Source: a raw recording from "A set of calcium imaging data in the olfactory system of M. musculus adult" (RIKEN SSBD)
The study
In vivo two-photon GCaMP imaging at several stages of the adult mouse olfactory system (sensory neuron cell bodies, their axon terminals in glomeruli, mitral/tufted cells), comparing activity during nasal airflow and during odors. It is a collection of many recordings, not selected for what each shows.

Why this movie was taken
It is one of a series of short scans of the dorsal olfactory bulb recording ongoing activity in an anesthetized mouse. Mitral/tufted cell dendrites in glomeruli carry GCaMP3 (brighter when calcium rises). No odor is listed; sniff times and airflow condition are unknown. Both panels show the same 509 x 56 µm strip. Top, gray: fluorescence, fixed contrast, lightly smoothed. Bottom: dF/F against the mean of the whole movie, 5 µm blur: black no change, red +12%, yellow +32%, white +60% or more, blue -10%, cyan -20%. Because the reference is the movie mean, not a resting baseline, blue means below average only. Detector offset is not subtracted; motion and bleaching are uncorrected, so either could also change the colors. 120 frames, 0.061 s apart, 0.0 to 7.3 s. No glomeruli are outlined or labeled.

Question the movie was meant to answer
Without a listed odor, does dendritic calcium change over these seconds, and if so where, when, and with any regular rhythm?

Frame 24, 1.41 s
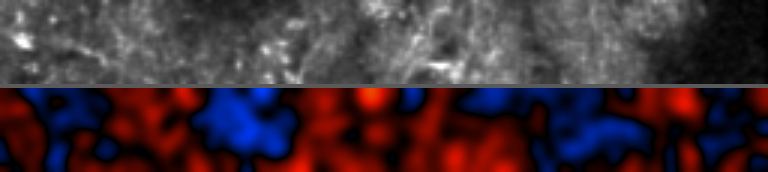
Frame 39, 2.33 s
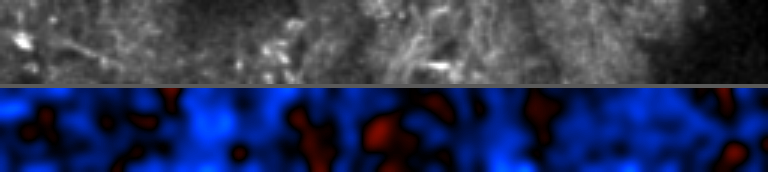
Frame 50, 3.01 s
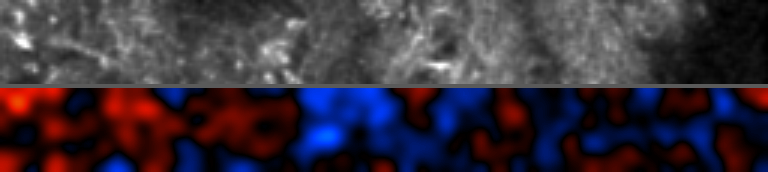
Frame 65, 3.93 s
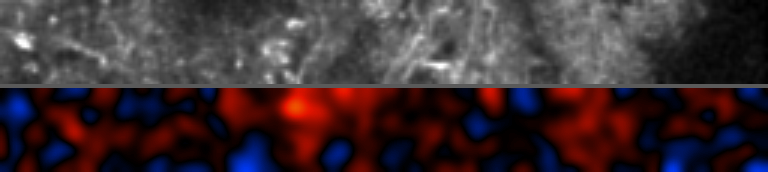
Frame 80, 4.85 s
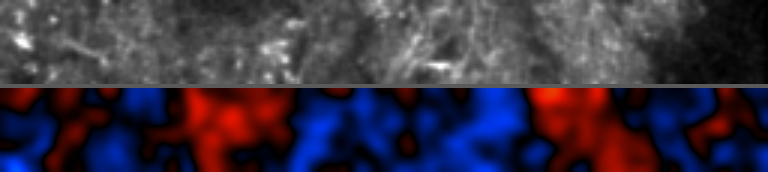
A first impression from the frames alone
One glomerulus-sized territory runs roughly opposite to both of its neighbours. Seen: at 1.04 and 1.41 s this territory is below average while neuropil just past the profiles is raised, and at 1.41 s part of the far-end side is raised too. At 4.17 s it is raised while both flanks are low. At 6.87 s it is low while both flanks are raised. At 2.70, 4.78-4.85 and 7.05 s it is raised while the stretch past the profiles is low. The sign flips at a sharp line among the profiles. The notes call this a delay of about 0.1 s behind the streak territory. Against its immediate neighbours the relation looks closer to half a cycle, with a slow component too: it is low when the neighbour is not at 1.0-2.4 s, and the neighbour is low at 2.7-3.7 s. Known: mitral and tufted cells can lock to different sniff phases, and interglomerular circuits carry inhibition. Inference: reciprocal inhibition, or opposite airflow preference of two receptor types, could produce a centre-against-surround pattern. Tissue tilting through focus is the main alternative.

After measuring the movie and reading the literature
Neighbouring glomeruli peak at different breath moments
In one recording of about 19 breathing-like cycles, one patch of mouse smell-relay tissue tended to brighten later than the tissue on either side of it, and was more than a quarter cycle away from one neighbour in 12 of 19 cycles, but it did not run opposite to both neighbours overall and nothing shows that it suppresses them.

The tests that would settle the cause (a breathing trace, a calcium-insensitive channel, blocking inhibition, a second scan of this field) cannot be run. The test of the headline claim came out against it: the territory is opposite to both flanks in 20-28% of frames, no more than phase-shuffled traces give.

The territory itself is real. A block about 65-75 µm wide behaves as one unit, with upper and lower halves together (r = 0.80) and sharp edges in the correlation map. It looks like one glomerulus, though none is outlined. In its bursts at 2.6-2.8 and 4.1 s it is 13-14% above trend while the adjoining strips are mostly near or below theirs, as the first reader saw.

Over the whole movie it is positively correlated with the far side (0.20 to 0.29) and only weakly negative with the strip past the profiles (-0.15, within chance). Below 1 Hz there is no see-saw. The same test finds an injected reciprocal signal.

What remains is timing within a shared 2.72 Hz rhythm, probably breathing. On average the territory lags the strip past the profiles by 134 degrees (111-155), the near far side by 86 and the streak by 37. With a different strip as clock, it stays within 90 degrees of its own phase in 16 of 19 cycles and the strip past the profiles in 19 of 19. The gap is not rigid: more than 90 degrees from that strip in 12 of 19 cycles, near-opposite in 8, and more than 90 degrees from both flanks in 7, mostly at 3.3-5.1 s. Pairwise consistency of this lag does not beat surrogates (p 0.25). So "roughly opposite" describes one side, in part of the movie.

Artefact is not closed. Even the dark area follows the rhythm, and motion and sharpness account for 0.20-0.41 of sniff-band variance. But subtracting the dark signal widens the gap, sideways shifts are under 0.1 µm SD, and tilt would hardly give a flat plateau with steep edges. Averaging and blur mix neighbours and should shrink the gap.

Of 3 other fields, all have the rhythm and none an opposed pair. Of 9 neighbouring pairs there, 3 differ by 51-57 degrees and none by 90.

The simplest account is one rhythm with a different preferred phase per territory, plus separate bursts. Different sniff phases without odor are known (PMC7378796). What is left is one widely separated adjacent pair in one movie; the likely source paper, unread, may already show such pairs. Inhibition is untested.

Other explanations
1) Reciprocal inhibition. Needed tests (GABA block, perturbing one glomerulus) cannot be run. For: T-B near-opposite (>135 deg) in 8 of 19 cycles; opposed to both flanks in 7 of 19; B 3-5% below trend in the 2.6-2.76 s burst. Against: B +3.7% at 4.05 s in a comparable burst; no slow negative correlation; positive r with far side. About 7%.
2) Tilt, axial motion or shared optical signal. Needed test (calcium-insensitive channel) cannot be run. For: motion/sharpness regression takes 0.20-0.41 of sniff-band variance; the dark area is locked too. Against: sub-0.1 µm lateral shifts, plateau with steep edges, bursts confined to T, gap survives dark subtraction. About 8%.
3) Chance: chosen frames plus narrow-band filtering of a short record. For: frame count at chance, T-B consistency p 0.25. Against: E-clock locking of T and B separately, each p < 0.001, without band-pass on T or B. About 15%.
4) Mitral- versus tufted-dominated dendrites: a sub-case of the favoured account (different phases in PMC7378796); no cell-type label, not testable.

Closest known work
Nearest opened: PMC7378796. Same: sniff-locking without odor in OSN glomeruli (anesthetized: 90.2% by inhalation average, 100% by warped alignment) and in mitral/tufted cells, with different preferred phases of the two types. Differs: OSN terminals and cells, not M/T dendrites in glomeruli; the passages read give no adjacent-pair phase difference. Left as new: a single adjacent pair about 134 deg apart on average, one movie.
PMC6397951 (opened): prestimulus signals more alike within a putative glomerulus than across; juxtaglomerular cells.
PMC8059884 (opened): glomerulus-specific inhalation dynamics on M/T dendrites; glutamate sensor, odor-evoked.
PMC6597857 (opened): inhalation-linked suppression, including with clean air.
PMC13116878 (opened): glomerulus-specific basal activity, partly airflow-driven.
PMC3610170 (opened): sniff-locked M/T odor responses in anesthetized mice.
PMC6367436 (abstract only): strong lateral inhibition scarce, from few unorganised glomeruli.

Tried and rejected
Opposed-to-both frame count: not above chance. Slow negative correlation: absent. T-B and T-A2 pairwise consistency against phase-randomised surrogates: not significant (p 0.25, 0.10), a result against a strict fixed lag. Pairwise coherence T-B: p 0.19-0.41. 10 of 10 blocks within 90 deg of the mean T-B lag: uninformative, as half of surrogates do the same. Strip-mean subtraction: negative by construction, unused. Motion/sharpness regression and dark subtraction: pattern stays. My first report's 70-120 deg steps in movies 29 and 60 came from a column map of partly low coherence; ROI traces give 57 deg at most, so that claim is withdrawn. Could the processing create it? The movie-mean reference and bleaching shift baselines and colour signs, and ROI averaging or blur mixes neighbours, which should shrink a phase gap; filtering can give a spurious steady lag, hence the E-clock test without band-pass on T or B. Saturated pixels 0.04%. Not repeated on raw, unsmoothed data, which are not provided.

